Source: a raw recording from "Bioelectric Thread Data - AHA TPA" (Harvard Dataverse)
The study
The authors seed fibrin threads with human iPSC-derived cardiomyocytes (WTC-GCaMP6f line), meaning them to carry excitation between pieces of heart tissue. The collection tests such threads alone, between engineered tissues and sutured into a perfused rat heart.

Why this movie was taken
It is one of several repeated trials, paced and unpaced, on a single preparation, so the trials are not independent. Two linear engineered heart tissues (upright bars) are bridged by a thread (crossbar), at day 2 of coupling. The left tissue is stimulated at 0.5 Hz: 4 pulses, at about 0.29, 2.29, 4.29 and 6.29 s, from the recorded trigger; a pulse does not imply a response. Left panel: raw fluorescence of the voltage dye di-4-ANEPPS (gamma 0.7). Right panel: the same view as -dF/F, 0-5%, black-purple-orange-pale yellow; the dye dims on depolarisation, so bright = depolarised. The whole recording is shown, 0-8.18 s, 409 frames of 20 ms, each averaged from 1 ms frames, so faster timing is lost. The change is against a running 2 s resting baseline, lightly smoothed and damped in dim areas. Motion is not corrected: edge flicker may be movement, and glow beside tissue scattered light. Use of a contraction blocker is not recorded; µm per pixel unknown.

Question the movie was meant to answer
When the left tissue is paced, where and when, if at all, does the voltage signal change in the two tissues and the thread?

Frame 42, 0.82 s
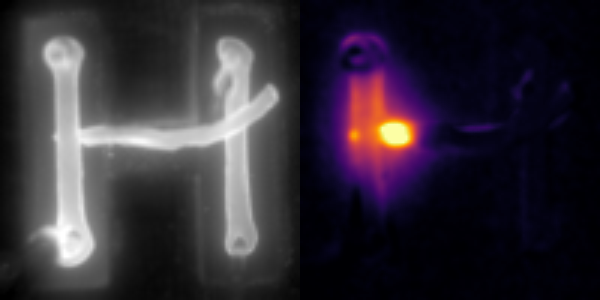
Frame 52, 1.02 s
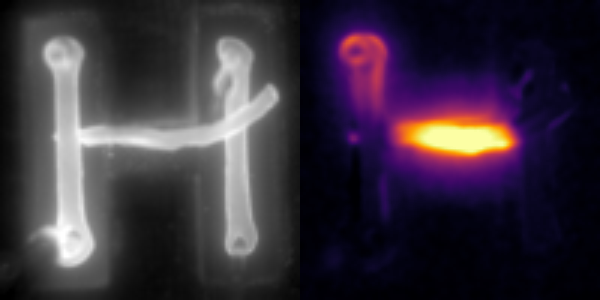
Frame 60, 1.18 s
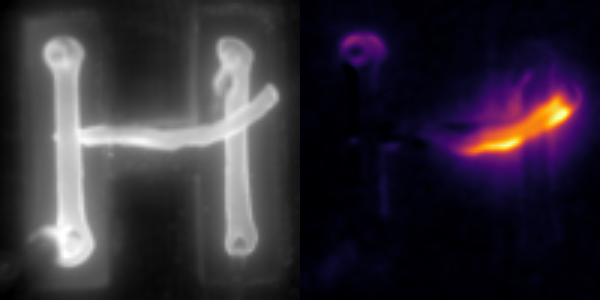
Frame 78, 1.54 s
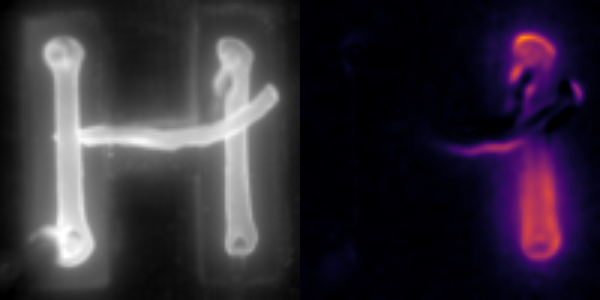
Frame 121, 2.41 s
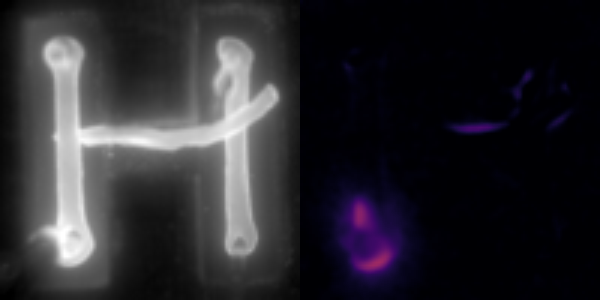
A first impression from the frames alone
Equal waits of about 0.1 s at both contacts, although the source-load relation is reversed. Seen: the left bar's front reaches the junction (0.68, 4.67 s) about 0.1 s before the root fires (about 0.77, 4.77 s). The right bar fires beside the crossing about 0.1 s after the thread's front has passed over it (about 1.20, 5.23 s). Established: a large source feeding a thin strand usually has an easy load, while a thin strand feeding a large bar is hard, so load mismatch alone predicts a longer delay at the exit. Inference: similar waits suggest that contact resistance, or a fixed-latency step such as stretch activation, sets the delay more than load does. Pull edges precede firing at both contacts (root by about 0.2 s, overlap by about 0.25 s), so the mechanical route stays open.

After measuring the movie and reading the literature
Equal waits at both contacts are a coincidence
In one lab-grown preparation paced slowly, the electrical wave waits about 0.12 s both entering and leaving the heart-cell thread, but with faster pacing the entry wait roughly doubles and many waves fail to enter, while all 29 complete thread beats passed the exit, which was never tested as fast.

The first reader saw that the impulse pauses about as long entering the thread as leaving it, and argued that contact resistance or a fixed-latency step, perhaps stretch, outweighs load mismatch. The tests that would settle the cause (pacing from the right, blocking gap junctions or contraction) are not in the data. What follows is timing from one preparation.

The pauses are there. In 8 of 8 beats at 0.5 Hz in two movies, the left bar's front precedes the thread root by 0.113-0.120 s, and the thread over the right bar precedes visible bar firing by 0.124-0.141 s. Absolute values are soft: the exit is 0.075 to 0.163 s depending on which overlap edge is used, and the entry depends on where the bar is timed. Two upstrokes at the junction pixels support a real step.

The equality does not survive a change of rate. At 1.5 Hz the entry wait is 0.24-0.27 s and grows on all 6 conducted beats; with 2 Hz pulses it is 0.28 s in 2 entries. The exit takes 0.15 and 0.11 s. The entry rise appears with every bar landmark tried. Entry succeeded for 8 of 8 waves at 0.5 Hz, 6 of 11 at 1.5 Hz and 2 of 14 at 2 Hz, while 29 of 29 complete thread beats in six movies captured the right bar. Exit wait stays near half the thread's conduction time. The contacts therefore do not share one fixed latency.

Load mismatch puts the hard step at the exit; here the entry fails. The comparison is unequal, since the exit never ran faster than about 0.93 Hz, and the thread is only modestly narrower than the bars (5-7 vs 8-9 px). A weakly coupled left contact is the simplest inference, so resistance survives from the first reading, on different evidence. Against it, the 2 Hz waves that enter are no larger than those that fail, and bar conduction itself slows, so the bar or a thread pacemaker may contribute; two entries cannot exclude the pacemaker. Stretch is not needed at entry: root motion is near noise at 1.5 and 2 Hz, yet the thread fires. At the exit motion begins before the bar fires, so stretch stays open.

Averaging to 20 ms cannot create dropped beats, and the raw panel shows the failures too. The 2-D view does hide tissue under the overlap.

The record reports only successful propagation; no source paper was found. The nearest known result is the rate-dependent atrium-AV node step delay (PMC10154624); delays near 0.09 s with sub-multiple capture are known for fresh engineered grafts (PMC12477673). What is left as new is the entry-exit comparison in a seeded thread: a new case of a known kind.

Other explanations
1. Load mismatch alone, about 10%. For: an exit wait exists and slows with rate. Against: failures are at the entry (17 failed entries in 045 and 047, against 0 of 29 exits). But the test is unequal: the exit sees at most about 0.93 Hz, the entry up to 1.7 Hz. Widths differ only modestly, so the predicted asymmetry is weak.

2. Fixed-latency step such as stretch, about 5% at entry, about 10% at exit. For: small root motion precedes firing at 0.5 Hz; thread motion on the exit side begins before the bar fires. Against: entry latency more than doubles; at 1.5 and 2 Hz root y-motion stays within about 0.018 px, near noise, and the thread still fires. Strain out of plane or inside the contact is invisible; use of a blocker is unrecorded.

3. Thread pacemaker beats that only look driven, about 20% for the 2 Hz movie, about 5% for 1.5 Hz. For: thread intervals of 3.51 and 3.54 s fall in the unpaced range (1.1-3.8 s), and entering waves are not larger. Against: lags of 0.277 and 0.279 s (n=2). At 1.5 Hz, 6 beats alternate strictly and lag drifts smoothly.

4. Display processing or glow, under 5% as the whole story. Two upstrokes are visible, and failed waves show only small thread dips in the raw panel (0.2-1.8%, against 5.5-6.4% on entry; two windows hold the tail of a prior beat).

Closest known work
Nearest: PMC10154624 (opened in passages), rabbit AV node and Purkinje junctions. The atrium-to-AVN step delay grows (26 to 89 ms) with rapid pacing while conduction beyond it stays relatively stable; block can occur at the atrium-AVN step, though in the beat quoted it occurred further on, at the His bundle. Same: rate-dependent, growing entry step and double upstrokes. Differs: native tissue, and block at several levels.

PMC12477673 (opened in passages): hiPSC engineered tissues in rabbit heart, delay 89±50 ms, ratios 2:1 to 4:1. Same: delay of about 0.1 s and sub-multiple capture at a fresh contact. Differs: one contact, intermittent entrainment, gap junctions judged unlikely.

PMC6610482 (opened in passages): hiPSC atrial-like narrow-to-wide monolayer, delay and 2:1 block near the expansion at high rate. Differs: here block is at the entry.

PMC6004416 (abstract only): contractile fibrin microthreads; coupling between tissues not addressed in the abstract.

Left as new: the comparison of entry and exit in one cardiomyocyte-seeded thread, in one preparation.

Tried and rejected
- Fixed 50% threshold timing at the junctions: mixes the two upstrokes and hides the wait.
- First automated entry waits for 1.5 and 2 Hz: thread glow was picked as a bar upstroke. Redone in checks.
- Whole-window displacement: x swings of 0.4 px follow the passing wavefront. Redone with gain-gradient terms, where x is still unreliable.
- 'Max outside beats': not used, because it includes beats in progress at the start.
- Earlier statement that the exit never saw more than 0.75 Hz: corrected. Unpaced pairs reach an interval of 1.08 s.
- Weak source as the explanation of which 2 Hz wave enters: not supported. Entering waves are no larger; their preceding intervals (0.606, 0.607 s) are on the long side, but n=2 and two longer ones (0.629, 0.634 s) just after a conducted beat failed.
- Right-to-left test: not possible, no such thread beat was found.
- Averaging and projection: 20 ms frames cannot create waits of 0.1 s or dropped beats. The 2-D projection hides the bar under the thread and makes absolute waits uncertain by about 0.05-0.1 s. The display clips the thread at 5%.

